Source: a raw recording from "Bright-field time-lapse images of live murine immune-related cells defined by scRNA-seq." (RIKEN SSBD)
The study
The depositors filmed single live mouse cells in bright field, then isolated each with an automated cell picker and profiled it by single-cell RNA sequencing, which gave its type. One set covers three cell lines (T cell, leukemia, hematopoietic progenitor), the other primary blood mononuclear cells.

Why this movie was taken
It is one of many single-cell recordings in a collection pairing label-free images with sequencing-defined types; it was not chosen for any event and may be uneventful. The cell was assigned to the leukemia line; the three lines were apparently imaged as a mixture (inferred from the file name). No treatment or stimulus is recorded; medium, temperature and substrate are unknown. Nikon Ti2-E, 20x objective, one focal plane, no fluorescent marker: grey levels are optical contrast and depend on focus. 30 frames, 1 min apart, 0 to 29 min. The field is a 32 x 32 µm crop, enlarged 4x from 100 x 100 px (0.08 µm per pixel as shown), with fixed contrast. The crop appears re-centred on the cell in each frame, so travel across the dish cannot be read; any other cell in view is of unknown type.

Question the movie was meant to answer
What do the shape, outline and internal texture of this one cell look like over 29 min, and do they change?

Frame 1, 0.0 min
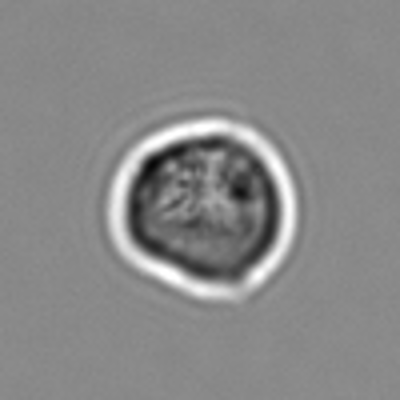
The system is a single mouse leukemia-line cell, a blood-lineage cell that presumably grows in suspension. In such cells a thin actomyosin cortex under the membrane sets the outline: its tension pulls the cell toward a sphere, while local weakening or actin assembly lets the membrane bulge or protrude. A large nucleus usually fills most of the interior, leaving a narrow shell of cytoplasm for mitochondria, vesicles and lipid droplets. With no label or recorded stimulus, the movie asks how far cortex and contents rearrange on their own in half an hour.

The cell is now compact and apparently intact, about 12–13 µm across, with no blebs or extended protrusions. Its outline is not a perfect circle: one side is flattened and meets the next at a blunt corner, so cortical tension or a weak contact with the substrate is probably uneven around the cell. The refracting rim is sharp elsewhere but loses more than half its contrast at this corner, as expected if the edge is thinner or out of focus there. The contents look polarised. Coarse granules and streaks, with one dense body near the edge, occupy the half away from that corner, whereas the region beside it is smoother. The smooth region could be organelle-poor cytoplasm or part of the nucleus; no nuclear envelope can be traced in this single focal plane. Neither a cleavage furrow nor an obvious metaphase plate is visible, which suggests interphase without proving it.

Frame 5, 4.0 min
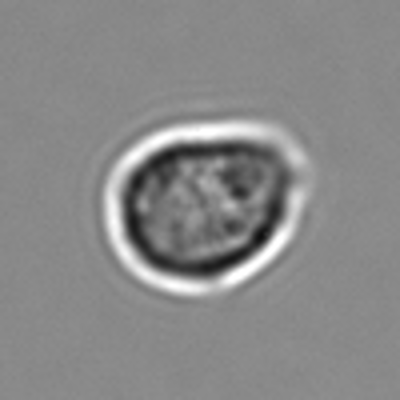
The cell is remodelling its cortex within minutes: the blunt corner is gone by 1 min, the cell stays nearly round with shallow angles through 3 min, and by 4 min it has lengthened and pushed out a blunt bulge on a new side. Tension probably evened out across the old corner, and the cortex then yielded or actin assembled elsewhere. The site may have been disturbed earlier: at 2 min bright curved lines stand just inside the rim, within about 30° of the later bulge, and are gone at 3 min. A membrane fold, a local detachment of membrane from cortex or a vesicle near the edge could each look like this. The refracting rim fades at the bulge tip, as expected if the cell is thinner there or that part lies out of focus; a small bleb and a short actin-driven protrusion both fit.

Finer contents shift from minute to minute, but a dense body, possibly a vesicle cluster or lipid droplet, is found on the side that later bulges in every frame from the start. This argues against much rolling and suggests that part of the initial asymmetry is kept, although focus change alters how sharp it looks and its identity between frames is not certain.

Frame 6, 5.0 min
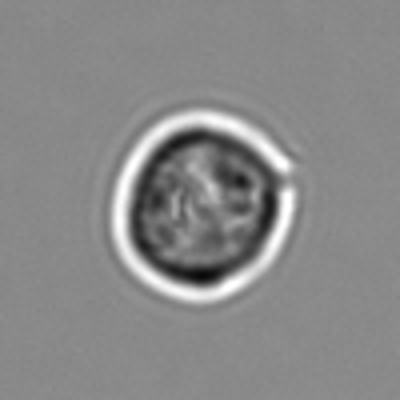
The cell is pulling its bulge back in and rounding up. Within a minute it shortens by about 1 µm along the bulge axis and widens by a similar amount across it, so contents are redistributed with no obvious loss of volume. Cortical contraction after a brief local yielding would do this, whether the bulge began as a bleb or an actin-driven protrusion.

Recovery is incomplete at the bulge site, where the refracting rim now breaks sharply at a small pointed corner. A thin residual process, a contact point or a small out-of-focus bleb could each bend light differently there. Rupture is unlikely, because the cell keeps its contrast and nothing visibly spills out.

The dense bodies stay beside this site, the darkest one nearly in place, which argues against much rolling over this minute and suggests they are real organelles or inclusions. Streaks sharpen in the opposite half, through organelle movement or a slight focus shift.

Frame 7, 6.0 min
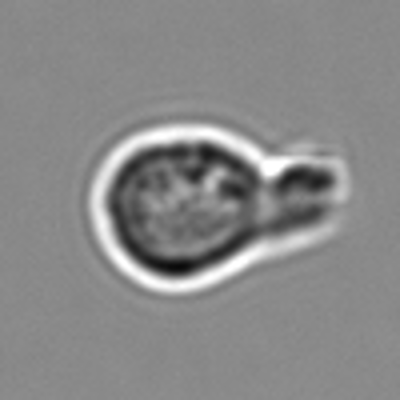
The cell has pushed a thick process out of the same site where it bulged at 4 min, giving it a hand-mirror shape. In one minute the process reaches about 6–7 µm, while the rounded body narrows by roughly 2 µm across that axis. This suggests cytoplasm is being squeezed out of the body through a locally weak cortex, probably by actomyosin contraction, with actin assembly possibly extending or stiffening the process. Its blunt, uneven end and elongated dense contents look less like a simple clear bleb than a cytoplasm-filled lobe. A trailing uropod is also possible, but re-centring hides any direction of travel.

The process appears continuous with the body along one side, so an attached particle or small neighbour is less likely. The nucleus probably stays in the rounded body, and nothing suggests division.

The rim break at 5 min now looks more like the start of this outgrowth, or a persistent weak site, than incomplete recovery.

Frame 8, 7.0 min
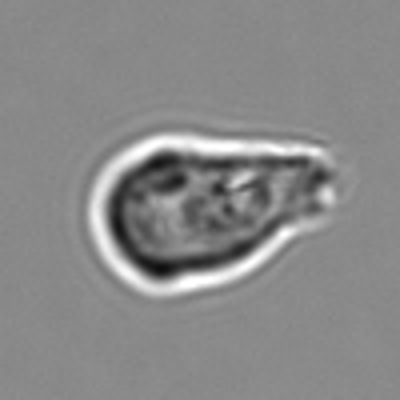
The cell has widened the neck between body and process, turning the hand-mirror into a tapered pear. The notch on one side has filled in, leaving that flank nearly straight, and granular contents now occupy the former neck. Cytoplasm and organelles have probably flowed into the process base, driven by cortical contraction around the body or drawn in as the neck cortex relaxed. Overall length falls only about 1 µm, so this is mostly redistribution, with perhaps the start of retraction. The continuous interior strengthens the view that the process belongs to this cell rather than to a neighbour.

The rounded end now has two opposing blunt shoulders, each followed by a slight inward dip, which hints at a contracting cortical band, though one frame cannot establish it. The process tip remains narrow and ragged, with a small bright spot that could be a fold, a tiny bleb or a contact point. The cell is clearly polarised in shape, but which end would lead, and whether the nucleus has moved, remain unknown.

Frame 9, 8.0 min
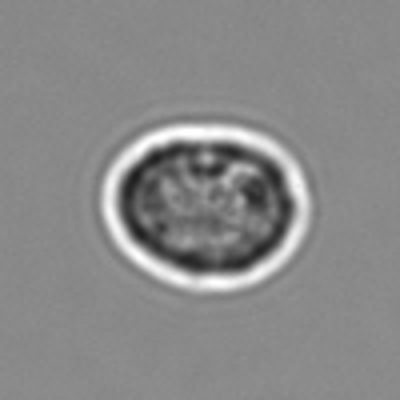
The cell has retracted its process and is returning toward a rounded state, so the outgrowth lasted only about two minutes in these frames. Its length falls by roughly 3 µm while its width grows by about 1 µm: the tapered half fills out to match the rounded half, leaving a smooth oval. Contraction of the process cortex probably drove cytoplasm back into the body as tension evened out; for blebs in general, expansion takes about 10–30 s and retraction 1–2 min [PMC4632591], so this pace fits a bleb but does not exclude an actin-driven process. The process could also have swung out of the focal plane, but the broad, closed end favours retraction.

The refracting rim is now continuous across the former ragged tip, which argues against rupture or firm anchoring there. Dense bodies remain near one flank and the former process base, while finer texture fills the middle. Mixing, rolling or focus change could all contribute, so individual organelles cannot be matched confidently.

The wider neck at 7 min now looks like early retraction, and the two shoulders, gone a minute later, give no support for a lasting contractile band.

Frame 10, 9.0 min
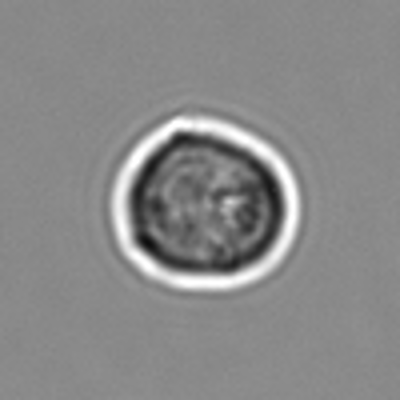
The cell is still rounding up after withdrawing its process. Its long axis shortens by about 1.5 µm while its width grows by roughly 0.5 µm, turning the oval nearly circular. The slight loss of projected area fits a cell becoming taller as cortical tension pulls it toward a sphere, without requiring volume loss. Rounding is slower than the 3 µm shortening of the previous minute, so the recoil may be nearing its end.

Tension is still uneven: a blunt corner has appeared on a flank that was smooth at 8 min, and a shallow dent lies elsewhere. The refracting rim bends at this corner but stays bright and continuous, unlike the sharp break at 5 min that preceded an outgrowth. The corner could be a new weak cortical site, a fold of surplus membrane or a contact point.

Granules still cluster toward one end, while curved texture surrounds a smoother area opposite, possibly the nucleus. The dense body near the flank is no longer distinct, through movement, rolling or focus change.

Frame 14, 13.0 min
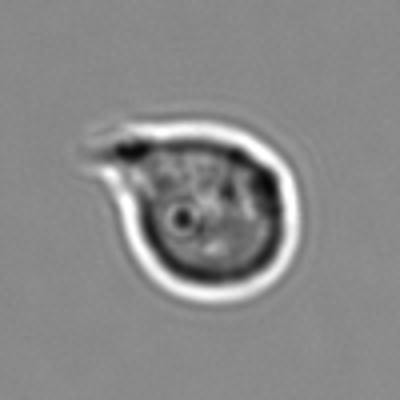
The cell is repeating its cycle of local outgrowth and recovery. The corner at 9 min became a shallow peak by 10 min but was gone at 11 min, when the cell was nearly round with only a tiny point elsewhere. By 12 min fine irregular projections interrupt the rim at one site, and by 13 min a tapered process extends there, about 3–4 µm beyond the body, with straightened flanks running into it. Small blebs, folds or actin-rich filaments at a weak cortical patch could have come first, with contraction then pushing cytoplasm in. Brief adhesion pulling out a tether-like tip also fits. A rim break has now twice preceded a process by a minute, whereas the 9 min corner led only to a small reversible peak. From 10 to 12 min the contents hardly turn, so the 10 min peak and the 12 min break, about 40° apart, were probably neighbouring patches of cortex rather than one site carried round.

Dense material persists near the flank away from the process from 11 min. The new dark body with a bright ring is probably a droplet or vesicle entering focus; its sudden appearance does not show that it formed now.

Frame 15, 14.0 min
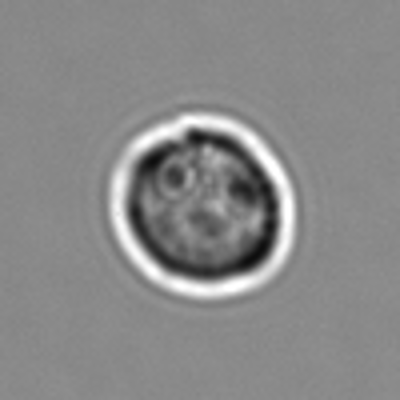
The cell has withdrawn the tapered process within a minute and rounded up, completing a second outgrowth and recovery. The body is nearly circular again, about 3 µm shorter along the former process axis, and the rim has closed across the old base. Cortical contraction probably drove the contents back as any brief adhesion let go. The process could have swung out of focus, but no neck remains to suggest it.

A small step in the rim, with dark material on either side, marks one site. It could be folded surplus membrane left by retraction or a fresh weak patch. It lies about 50° around the edge from where the process stood, and the ringed body has shifted by a similar angle in the same direction. Rolling of a loosely attached cell could explain both, making the step the process remnant, but other dense bodies do not clearly follow. The ringed body's fainter, broader core suggests that it also moved in depth or that focus changed.

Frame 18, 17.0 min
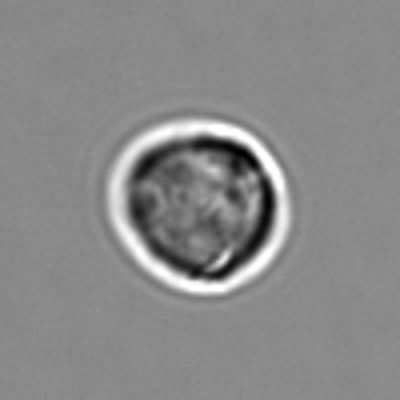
The cell keeps remodelling its cortex, but now through small, quickly reversed deformations rather than long processes. The step seen at 14 min gives way to a broad peak close to the same place at 15 min, with a fainter-rimmed corner beside it; both have gone by 16 min. An oblique fold-like line then crosses the rim on another flank. By 17 min the fold is gone, and a bright crescent about 2–3 µm long lies just inside a blunt corner farther round. A small bleb partly separated from the old cortex could leave such a boundary; folded surplus membrane fits equally well. The successive sites move one way round the edge, roughly 75–80° a minute from 15 to 17 min, so a travelling weak zone is conceivable, but separate events a minute apart would look the same.

The contents do not turn with these sites. By 15 min the ringed body is back within about 10° of the place it held at 13 min, while the peak remains where the step was. The ringed body then drifts outward by about 2 µm to the edge on its own side and blurs by 17 min, through transport, tilting or focus change. This argues against my 14 min suggestion of simple rolling.

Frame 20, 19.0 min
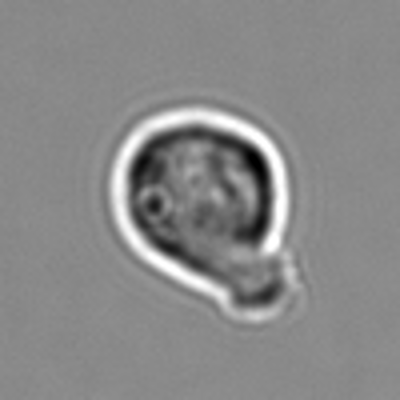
The cell has begun a third outgrowth-like event, pushing a broad lobe through the region marked by the bright crescent at 17 min. That crescent gives way at 18 min to a short faint stretch of rim while the cell stays nearly round. By 19 min a lobe about 6 µm wide reaches 4–5 µm beyond the body. The order fits local cortical weakening or detachment, followed by cytoplasm pushed out under actomyosin-generated pressure. The lobe's base opens into the body and holds fine texture, which supports cytoplasmic inflow. Its thin, uneven outer edge could be small blebs, membrane folds or actin-driven ruffles.

A rim break has now preceded a process by a minute three times, so it looks like an early sign of outgrowth, though not a reliable one. The crescent makes a partly detached bleb more plausible than surplus membrane alone, and the bright lines inside the rim at 2 min likewise came two minutes before a bulge nearby.

The ringed body stays on its own flank, about 110° round from the lobe, and sharpens, probably through depth change. The rest of the contents also keep their orientation from 18 to 19 min, so large rolling is unlikely here.

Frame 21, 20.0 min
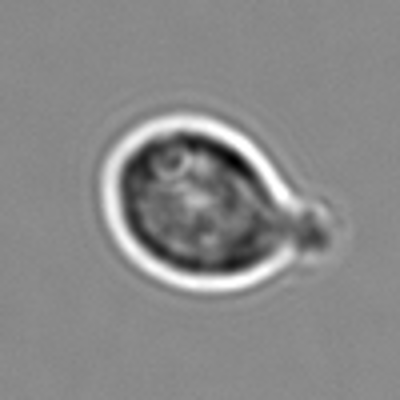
The cell is converting its broad lobe into a short, narrow process, probably retracting it from the base. The mouth is pinched from about 6 µm to roughly 3 µm, and a small dark knob projects about 3 µm beyond a teardrop-shaped body whose flanks taper into it. Cortical contraction around the neck could drive lobe cytoplasm back into the body, leaving residual membrane and dense contents at the tip. The dark texture runs through the neck, so the knob still appears connected and nothing shows it pinching off. The end resembles the 6–7 min process, which retracted through a tapered stage.

The process now sits about 45° round the edge from the lobe. The ringed body, if it is the same one, has moved about 4–5 µm the opposite way around the cell and lost its dark core. A simple in-plane turn cannot explain both. Sideways shift of the weak cortical zone, internal flow, or tilting out of plane could contribute. A fresh outgrowth beside a vanished lobe is also possible.

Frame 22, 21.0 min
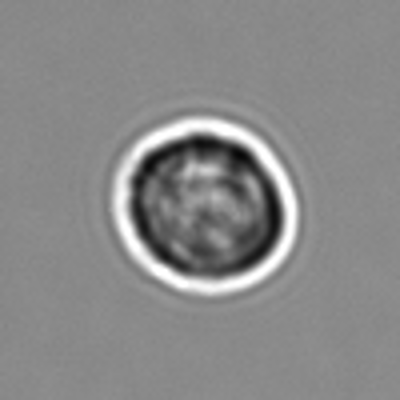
The cell has drawn its knobbed process back in and rounded up, completing a third outgrowth and recovery about two minutes after the broad lobe was seen. It shortens by roughly 3–4 µm along the process axis while its width barely changes, and the refracting rim closes across the old neck. Cortical contraction probably pushed the remaining cytoplasm back into the body. No fragment lies beside the cell, which favours retraction over pinching off, although a fragment could have drifted out of focus. The narrow process at 20 min therefore fits a late stage of lobe withdrawal better than a fresh outgrowth, though the sideways shift stays unexplained.

Cortical tension is not fully even: one flank beside the old neck is flattened, and a shallow peak marks another part of the edge, without a rim break. The ringed body is no longer distinct, and a bright patch lies near its former place. Curved texture now encircles a mottled centre, possibly the nucleus; internal mixing, tilting or focus change could all explain this.

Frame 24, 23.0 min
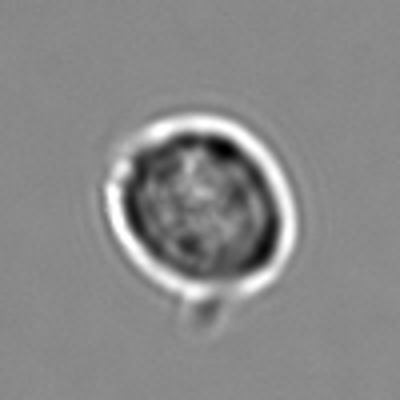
The cell has started a fourth outgrowth-like cycle and is already partly through recovery. By 22 min it pushes out a blunt process, about 4 µm wide and reaching about 2 µm beyond the body, with flanks tapering into it and an open base. By 23 min the body has closed into an oval, leaving a faint knob outside a gap in the refracting rim. Cortical contraction at the base probably squeezed cytoplasm back into the body, leaving a thin remnant. The weak contrast also fits a knob lying partly out of focus, so its connection, or any pinching off, cannot be judged. A fresh small bleb at the same site is possible too.

The rim was continuous at 21 min, so a visible break is not a necessary forerunner of outgrowth, as my 19 min note might suggest. A ragged break now appears roughly 140° round from the knob, perhaps a second weak cortical patch or a membrane fold. The contents keep their arrangement better than the outline does: a curved band along one flank persists from 21 to 23 min and a dim round patch from 22 to 23 min, with a turn of no more than about 20°. The outgrowth therefore arose in a cell that was hardly rolling.

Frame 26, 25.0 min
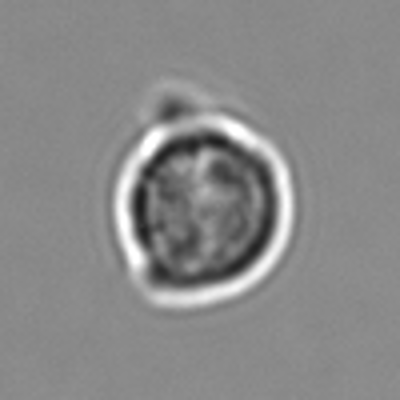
The cell finishes its fourth outgrowth cycle and then starts a fifth. By 24 min the knob is gone and the refracting rim is closed all round, including the ragged break. No fragment lies beside the cell, which favours retraction over pinching off. By 25 min a low cap with a dense core, 2–3 µm high, stands on nearly the opposite side from the old knob. A dim but continuous rim runs beneath it, as expected for membrane lifted off the cortex as a bleb; the remnant of a lobe that rose and withdrew between frames would look similar.

A blunt corner with a fading rim also appears about 130° from the cap, close to the spacing between knob and break at 23 min. Two persistent weak sites would have had to turn 40–50° with the cell, but the contents, including the curved band along one flank, turn by only about 10° and the other way. New sites, or cortex sliding over the contents, are therefore more plausible than the whole cell rotating.

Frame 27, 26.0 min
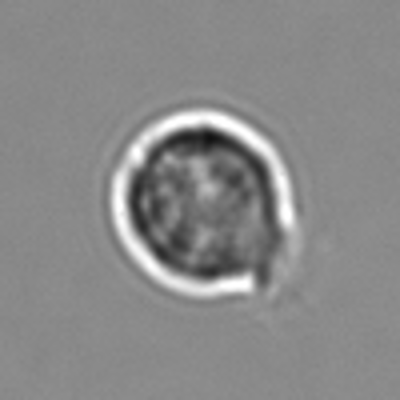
The cell has withdrawn its cap and opened a new weak site in the cortex well round the edge, roughly 145° away, probably the start of a sixth outgrowth. The refracting rim has closed where the cap stood and no fragment lies nearby, so the cap probably collapsed back. On a stretch that was smooth at 25 min, the rim now breaks over about 5–6 µm. Both flanks straighten toward this corner, and grey contents reach it, as if cytoplasm is pressing out through a weakened cortex. Faint wisps outside could be thin ruffles, small blebs or membrane folds. Leakage cannot be excluded, but the rest of the cell keeps its contrast and shape.

A small step in the rim marks another flank, nearly 170° from the gap. The two sites at 25 min were about 130° apart, and the contents turn by less than about 10° over this minute, so these are not the earlier pair carried round by the cell. New sites forming, or cortex sliding over the contents, still fit better.

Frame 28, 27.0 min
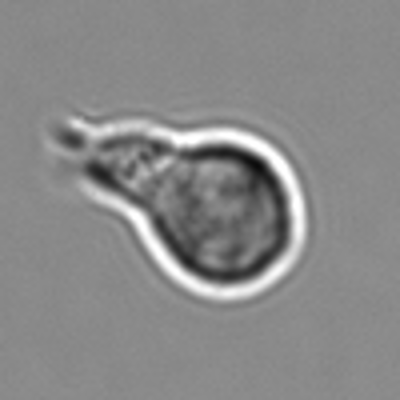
The cell has thrown out its longest process so far, but not where I expected. The process reaches roughly 8–10 µm beyond the body, with a base about 6–7 µm wide, while the body narrows by about 1 µm. As at 6 min, this fits actomyosin contraction squeezing cytoplasm through a yielding patch of cortex. Granules fill the process and the body looks smoother, so organelles have probably moved in while the nucleus stays behind. A short bright bar at the neck could be a membrane fold or leftover old cortex.

The process stands near the small step seen at 26 min, whereas the wide rim gap almost opposite has closed, so my prediction of outgrowth there looks wrong unless the cell turned about half a revolution within the minute. Turns of about 10° in each of the two minutes before make that unlikely. The closed rim also makes leakage there unlikely.

The ragged end, split into a dark knob and a second strand, could reflect small blebs, retraction fibres or brief adhesion. A uropod remains possible, since re-centring hides travel.

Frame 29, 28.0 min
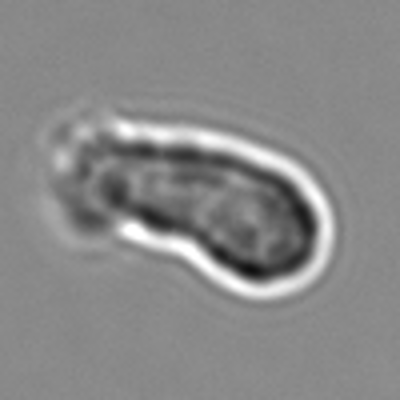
The cell is pouring more of itself into the new process instead of withdrawing it. The rounded body narrows by roughly 2 µm, while the former process swells to about 9 µm wide and overall length grows by 1–2 µm, making a nearly even, slightly bent sausage. Continued actomyosin contraction around the body, with a softened cortex ahead, would drive this flow. Only a shallow dent on one flank recalls the neck. The bright bar there is gone, so it was probably a transient fold or old cortex that cleared.

The narrow, split tip has become a ragged fan about 10–11 µm across. Its weak contrast suggests thin ruffles or clustered small blebs, though defocus contributes. This makes a leading front more plausible than a uropod or retraction fibres, but re-centring hides whether the cell advances. Curved texture in the rounded end may outline the nucleus, still behind. The neck also widened at 7 min, just before retraction, so lasting polarity is unproven.

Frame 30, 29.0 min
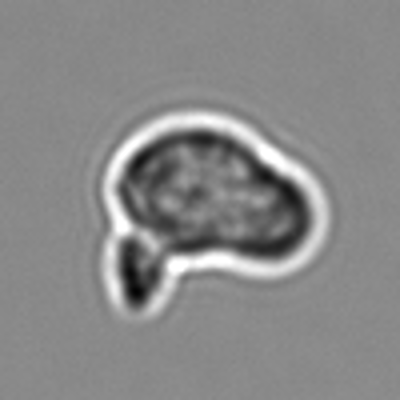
The cell has lost its ragged fan and gathered its contents into the former front. Overall length falls by several µm, the former front rounds up to about 11 µm across, and the opposite end becomes the smaller lobe. Contraction at that end could still be driving cytoplasm forward while cortical tension rounds the receiving lobe. Shallow dents on both flanks mark the junction, perhaps a contractile band or a waist around the nucleus; they are too weak to suggest division.

A dense, sharply bounded process about 6 µm long now stands sideways beside the former fan, probably its condensed remnant, though a fresh outgrowth would fit. A bright bar again crosses its neck, as at 27 min: a fold or old cortex at the base, or partial separation. The fan's loss within a minute weakens my 28 min case for a leading front.

Across 29 min, this cell, with no recorded stimulus, repeatedly changes outline and texture without settling on a lasting polarity; what drives this remains untested.

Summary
This mouse leukemia-line cell is probably shaped by competition between cortical tension, which rounds it, and local yielding or actin-driven protrusion, which deforms it. It starts compact, 12–13 µm across, with one blunt corner (0 min). It bulges at 4 min, partly recovers at 5 min, extends a thick process at 6–7 min, and retracts to a smooth oval by 8 min. Further outgrowths appear at 13, 19–20, 22–23 and 25 min, each gone or nearly gone within about two minutes. Smaller peaks, folds and rim breaks come between them, including bright lines inside the rim at 2 min and a bright crescent at 17 min, each seen two minutes before a nearby outgrowth. From 27 min the response is larger: a long process forms, much of the contents moves into it by 28 min, and at 29 min the cell is an elongated two-lobed body with a dense side process. Actomyosin-driven flow through weak cortex fits these cycles, and blebs elsewhere expand in 10–30 s and retract in 1–2 min [PMC4632591], but neither myosin nor actin was seen directly and one frame a minute misses most of each expansion. No division or clear rupture appears.

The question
The shape and outline clearly change. The cell alternates between near-round or oval states (0, 8 and 17 min) and bulged, capped or elongated states (6–7, 19, 25 and 27–29 min), and it does not end as it began. Internal texture also changes: coarse granules and streaks at 0 min give way to shifting patches, and granules enter the process at 27 min. The movie answers clearly for outline, but only partly for texture, because organelle movement, tilting and focus change cannot be separated in one plane. In-plane rolling can be limited: where contents can be matched, as at 10–12, 17–19 and 21–26 min, they turn by about 20° a minute or less, while outgrowth sites jump much farther round the edge. It cannot show whether the cell migrates or what drives the changes. Three other leukemia-line recordings in the set differ widely: two deform at least as often, and one stays round throughout, so this cell is neither unique nor representative.

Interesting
1. Outgrowths seem to come closer together, at about 6, 13, 19, 22, 25 and 27 min, but not steadily larger: they reach about 7, 4, 5, 2–3, 3 and then 8–10 µm. This could be chance, growing contractility, adaptation to the dish, or stress from light or handling. Confidence is low: it is one cell sampled each minute, and the three comparison leukemia cells show no such rise. Film many cells faster, varying light dose and temperature, with a viability dye.

2. The 17 min crescent, the dim rim under the 25 min cap and the bright bars at 27 and 29 min could be old cortex left beneath detached membrane, implying bleb-like outgrowth. Confidence is moderate for the crescent and cap, low for the bars and for the 2 min lines, since folds fit too. Image membrane and F-actin together, and compare myosin inhibition with Arp2/3 inhibition, remembering that partial Arp2/3 loss itself triggers blebbing in T cells [PMC7028084].

3. Most contents move into the new lobe at 27–28 min, leaving a smaller opposite end by 29 min. This could be the start of amoeboid polarity, or another failed cycle; confidence is low. In zebrafish progenitors, contractility fluctuations above a threshold are amplified instead of relaxing, blebs fail to retract and the cell polarises [PMC4328143]. Another leukemia cell in the set keeps an elongated form with a ragged end through its last four frames, so such a state is within the line's range. Record longer without re-centring, with nuclear and myosin labels, and compare confined with unconfined cells.

